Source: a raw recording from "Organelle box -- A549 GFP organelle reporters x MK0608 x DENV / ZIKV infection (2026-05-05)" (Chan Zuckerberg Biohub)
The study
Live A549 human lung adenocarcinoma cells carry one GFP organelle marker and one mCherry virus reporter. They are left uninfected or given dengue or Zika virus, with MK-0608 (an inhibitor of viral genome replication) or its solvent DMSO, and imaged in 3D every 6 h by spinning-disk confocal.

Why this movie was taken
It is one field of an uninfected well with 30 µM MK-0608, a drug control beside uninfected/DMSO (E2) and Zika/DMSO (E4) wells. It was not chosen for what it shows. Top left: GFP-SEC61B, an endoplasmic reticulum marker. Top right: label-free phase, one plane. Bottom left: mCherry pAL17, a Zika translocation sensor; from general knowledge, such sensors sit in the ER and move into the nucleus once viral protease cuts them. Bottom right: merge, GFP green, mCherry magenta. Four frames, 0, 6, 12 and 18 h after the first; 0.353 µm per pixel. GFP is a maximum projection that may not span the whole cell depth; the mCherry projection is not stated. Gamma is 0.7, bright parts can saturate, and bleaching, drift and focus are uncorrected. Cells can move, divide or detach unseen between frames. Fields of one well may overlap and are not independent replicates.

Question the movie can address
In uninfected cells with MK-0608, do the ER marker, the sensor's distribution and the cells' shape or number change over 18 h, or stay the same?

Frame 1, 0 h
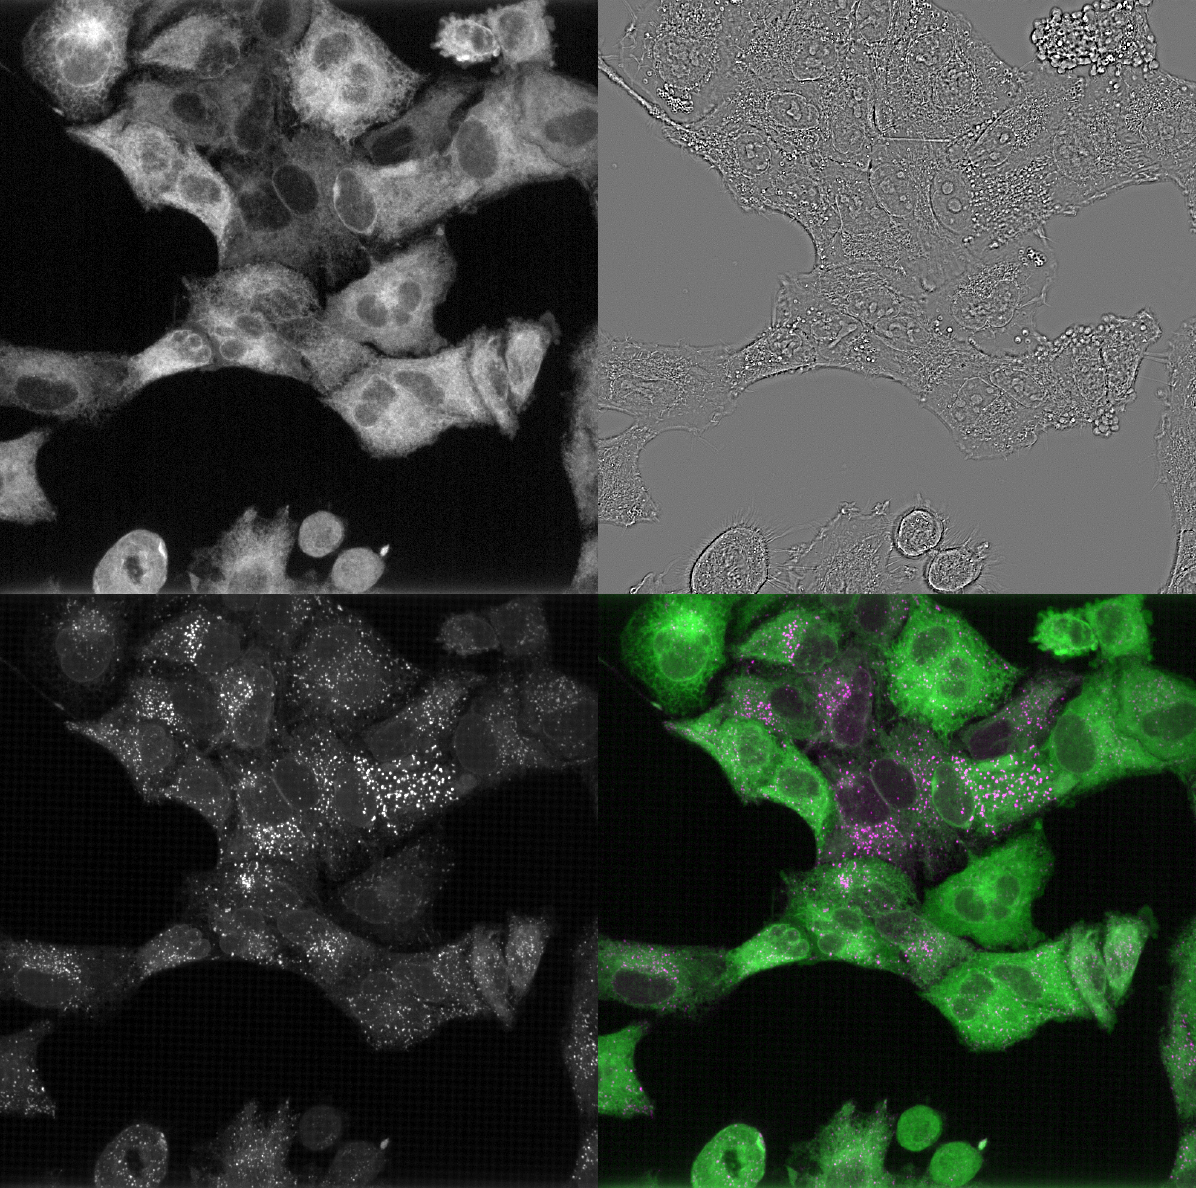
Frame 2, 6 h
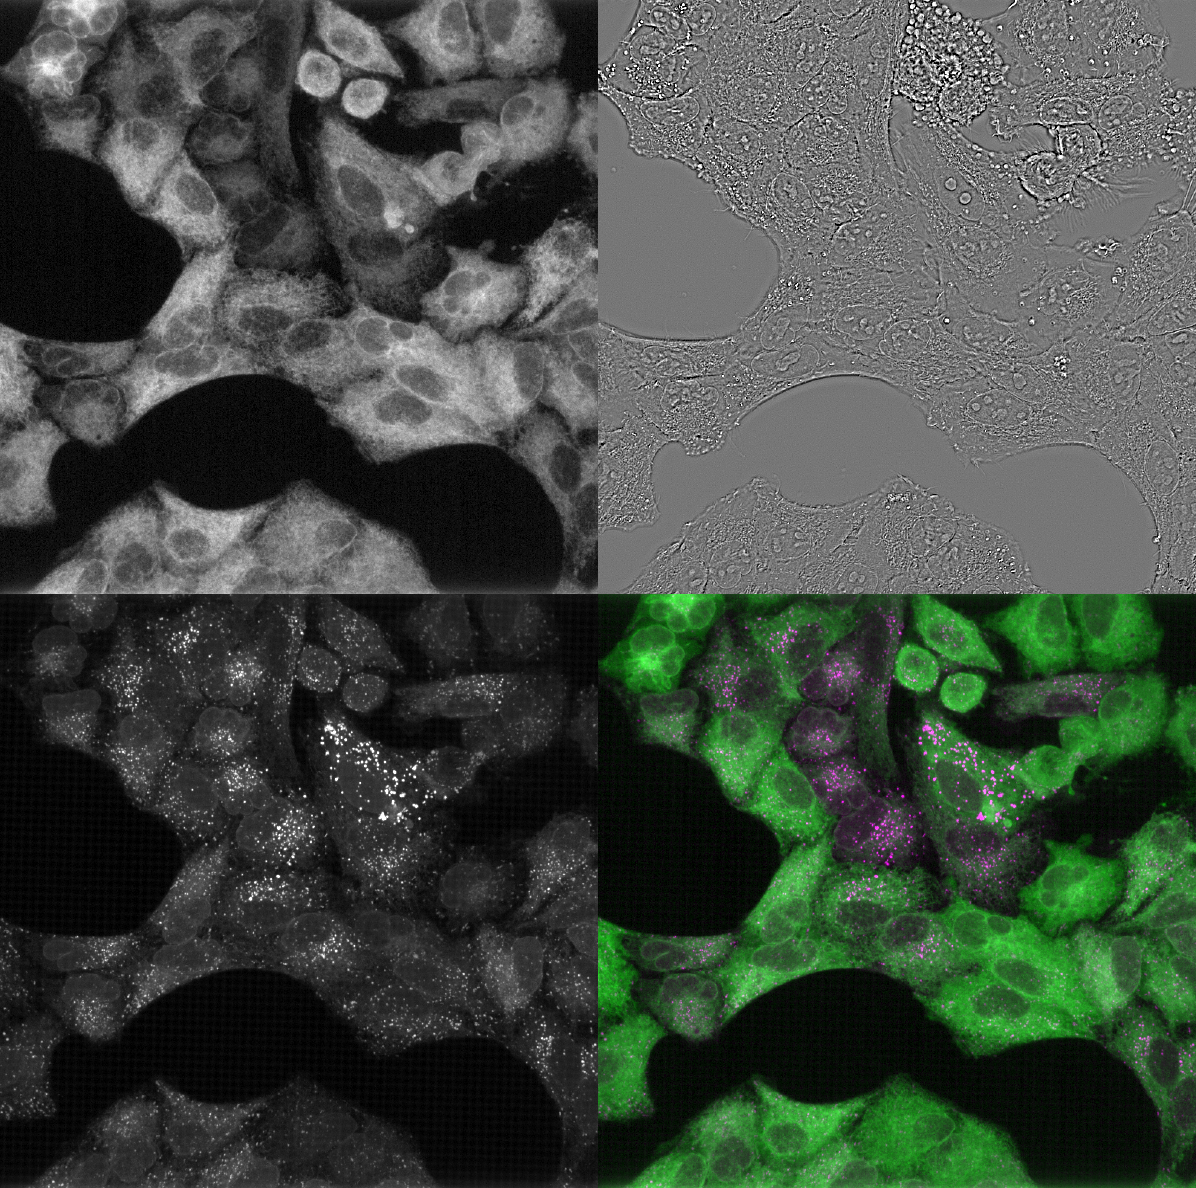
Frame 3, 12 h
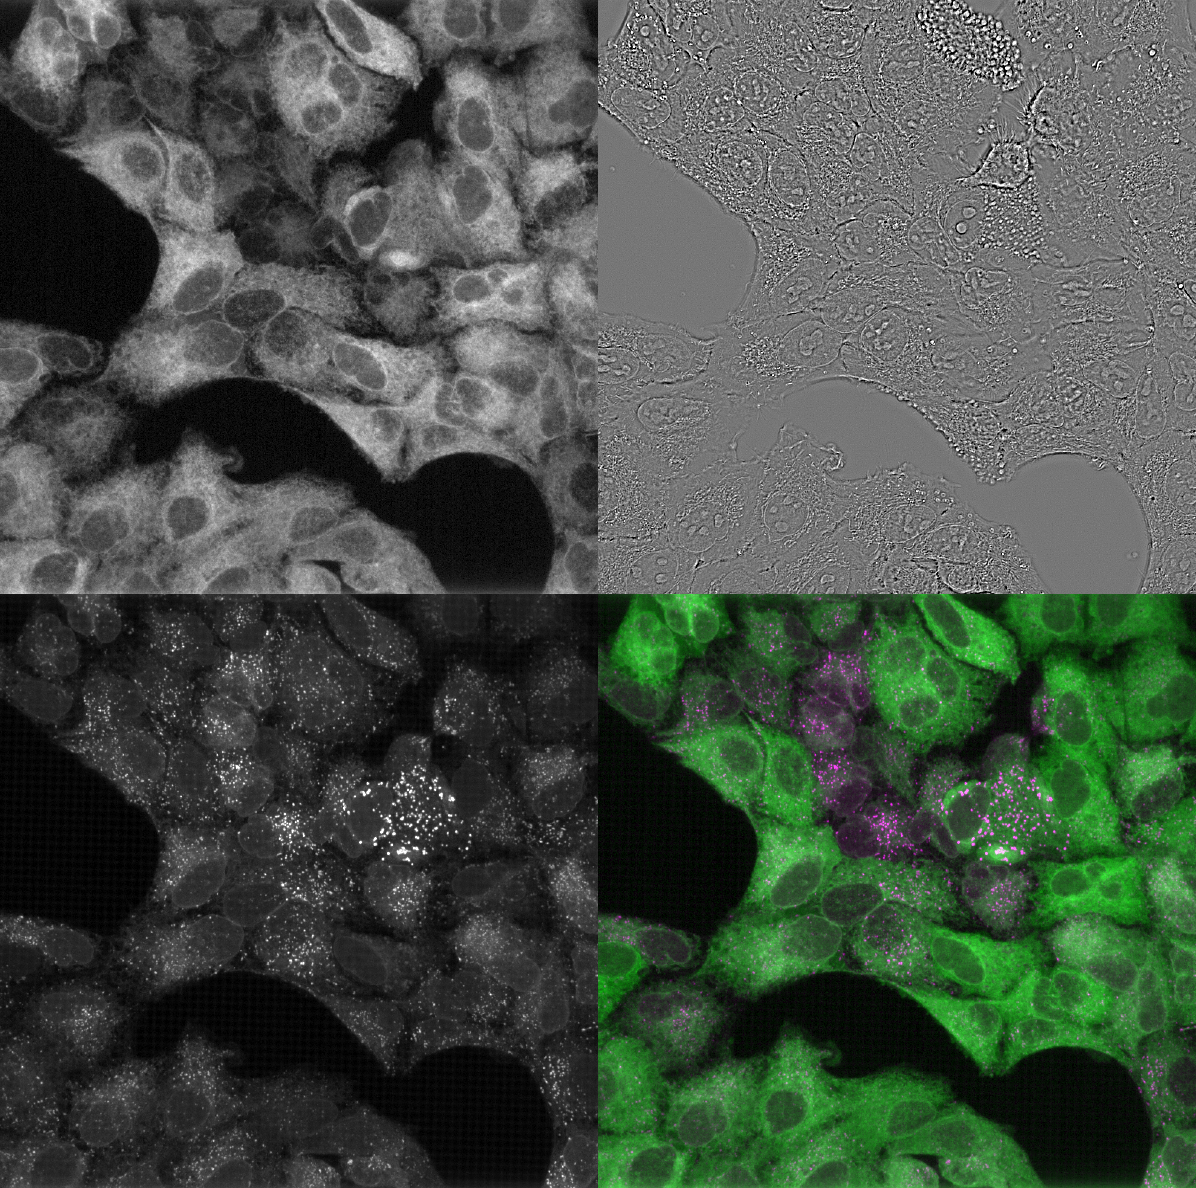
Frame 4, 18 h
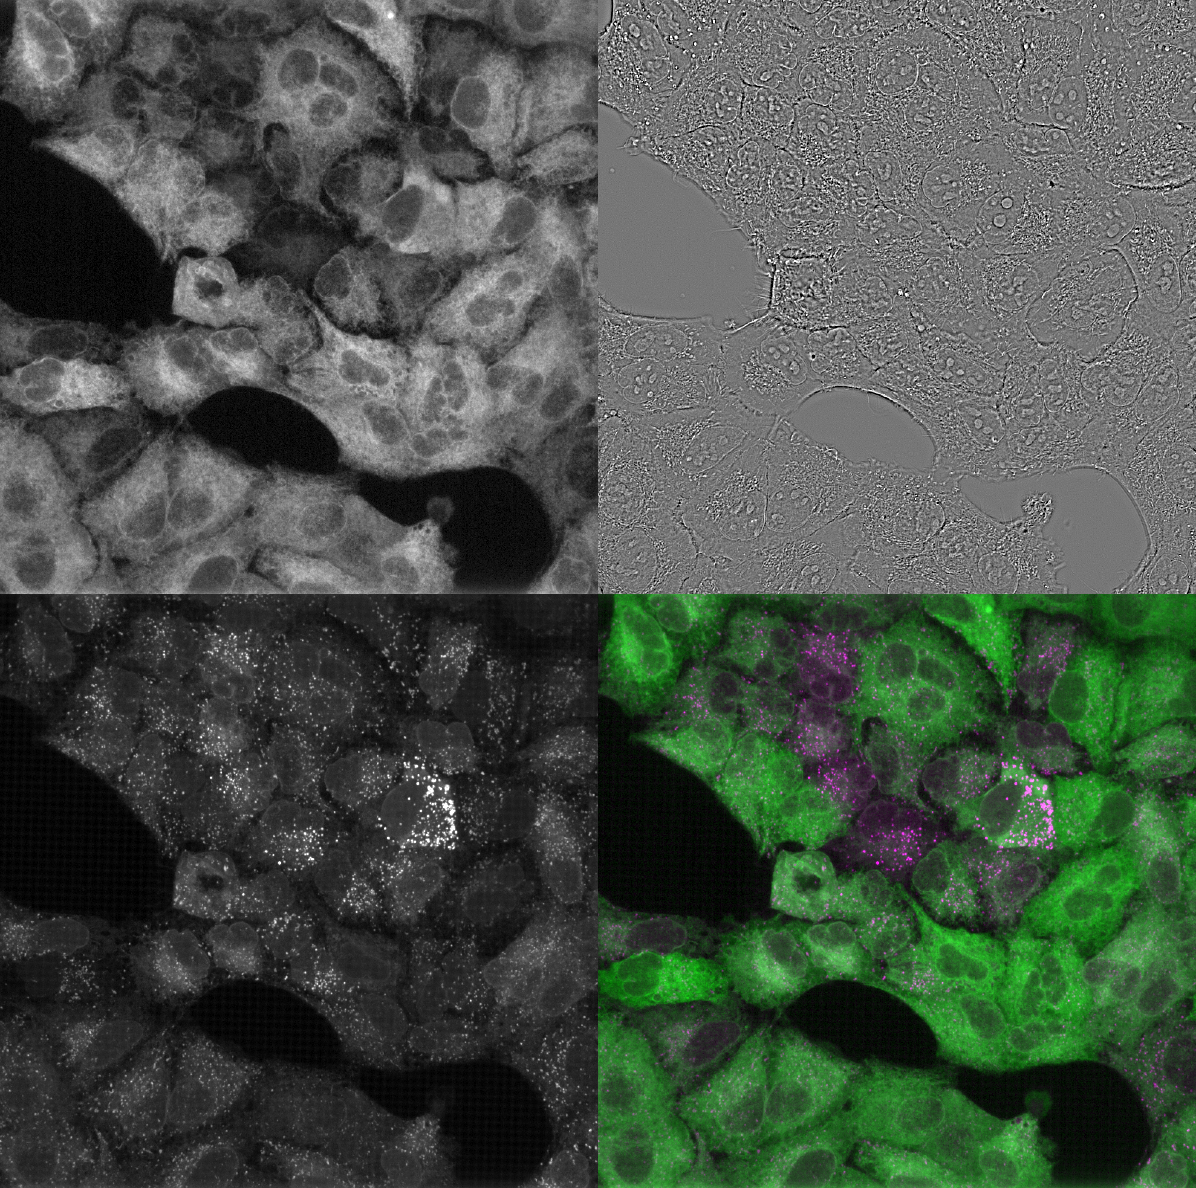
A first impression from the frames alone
Dense SEC61B bodies, one carrying sensor puncta, appear beside the nucleus and are lost within hours. Dense SEC61B bodies lie by the nucleus at 6 h, one carries sensor puncta at 12 h, and none is distinct at 18 h. The sensor stays out of the nucleus and the well is uninfected, so a body resembling the SEC61B gathering in Zika cells can arise without virus. Possible causes are ER whorls, ER-phagy of a sensor-loaded ER domain, or an engulfed fragment of a neighbour. This matters for any screen that scores infection by SEC61B condensation. It is one cell, and saturated puncta may exaggerate the overlap.

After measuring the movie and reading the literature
Dense ER clumps in two uninfected cells
In five uninfected movies, two cells (one with the drug, one without) formed a compact clump of endoplasmic reticulum beside the nucleus; in the first cell it is probably the cell's own membrane gathered or thickened, and such clumps are far commoner in the one Zika movie checked.

The test that would settle this, single fluorescence planes through the body, cannot be run: GFP is supplied only as a maximum projection. A projection can turn thicker cytoplasm or an overlying fragment into a bright body, and can place puncta over it that lie at another depth.

Flavivirus infection gathers the endoplasmic reticulum into dense masses, so it matters whether uninfected cells can look similar. The reader pointed to one cell in an uninfected, MK-0608-treated well, followed here by its two large nucleoli and very bright sensor puncta.

The dense SEC61B bodies are there. One of about 58 µm2 lies against the nucleus at 6 h with a small sphere beside it, and an oval of about 55 µm2 lies at the cell margin at 12 h, with GFP two to three times the local level and unclipped. The time course is softer than claimed: a dense band exists at 0 h, and a lobe and cap remain at 18 h. Birth and loss of one body are not shown.

Away from puncta, the sensor-to-SEC61B ratio of the dense areas matches the cell's own cytoplasm at 0, 6 and 12 h, though it is lower at 18 h, while sampled neighbours vary widely. That favours the cell's own ER. Against it, two rounded neighbours have a similar ratio, so an engulfed or overlying fragment remains the chief rival, especially for the sphere. Bright puncta are enriched in the body in 1 of 4 frames (12 h, p 0.02, about 0.08 after correction). The phase plane hints that granules lie inside an organelle-poor oval, but tests of puncta against phase granules were inconclusive. ER-phagy has no specific support.

Across 5 uninfected movies, 2 cells showed a compact body: this one, and one in DMSO at 18 h. The other 48 of 51 detector hits were diffuse ER, nuclear rims or rounded cells. The DMSO body's ratio exceeds its sampled surroundings, so its origin is less clear. The one Zika movie had 44 strong automated hits against 1 to 6 per uninfected movie. Cells were not counted, so no rate is given. Neither virus nor MK-0608 is needed for the appearance; what causes it is untested. A screen scoring single bodies could misread such cells, but their number here is small.

The nearest paper opened is PMC8026990: Sec61β whorls that form under strong ER stress and vanish within 6 h of its removal. What is left as new is a small caution: two uninfected reporter cells with a similar appearance, with no known stressor and no ultrastructure.

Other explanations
1) Engulfed or overlying fragment of a neighbour or dying cell, about 18%. For: rounded cells adjoin at 6 and 12 h with a matching ratio; the 6 h sphere is smooth and round. Against: no strong refractile border in phase. Best for the small sphere.
2) Overlap of two cell layers at an edge, about 7%. For: the 12 h oval lies on the cell margin. Against: the neighbour there is dimmer in GFP and differs in ratio.
3) ER-phagy of a sensor-loaded domain, about 4%. For: puncta enriched at 12 h. Against: no enrichment in the other 3 frames, puncta lack extra SEC61B (acid quenching of GFP could hide it), size far above an ordinary autophagosome (established knowledge), no marker.
4) Bleed-through, saturation or display, about 1% for the SEC61B body: bright GFP in Zika cells adds little mCherry (0.068 vs 0.052), and GFP is unclipped. One very bright GFP cell in E3_8 does have raised mCherry (0.148 vs 0.061), but the Zika cells show this need not be bleed-through. Saturation does enlarge the puncta.
5) MK-0608 effect: not supported; one DMSO example, one well per condition.

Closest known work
NEAREST, PMC8026990 (opened, passages read): Sec61β-labelled ER whorls under thapsigargin and other ER stress, gone 6 h after withdrawal, without needing ATG12; Sec61β overexpression did not increase them. Same: Sec61β-rich, reversible within hours. Different: known strong stressor and EM proof; here neither.
PMC8430881 (opened, passages read): mobile, reversible ovoid OSER bodies up to 10 µm in plants, induced by an HMGR membrane domain.
PMC9640912 (opened, passages read): DENV-infected U2OS gain perinuclear ER signal over 20 h; 12 mock cells do not. No rare mock-cell body in the passages read.
PMC3931630 (opened, passages read): mRFP/mCherry persist in lysosomes; a possible but untested reason for the puncta.
PMC2737311, PMC7804115 (not opened; search result): OSER from overexpressed ER proteins.
LEFT AS NEW: only that two uninfected A549 reporter cells show such a body without a known stressor.

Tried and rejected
Do puncta sit on phase granules? At zero lag, mean phase at puncta was within about 1.6 SD of shifted controls in all frames. A lag map put the best match within 1-2 px of zero at 12 and 18 h but 7 px away at 0 and 6 h. Inconclusive, so lysosomal identity is not claimed.
GFP-mCherry pixel correlation in bodies was weak (0.08, -0.14, 0.30, 0.01).
The detector finds Zika bodies but in uninfected fields picks mainly diffuse ER, rims and rounded cells, so its uninfected counts are upper bounds.
A lower mCherry/GFP ratio in Zika bodies (median 0.11 vs 0.27) is expected once the sensor leaves the ER; not a finding.

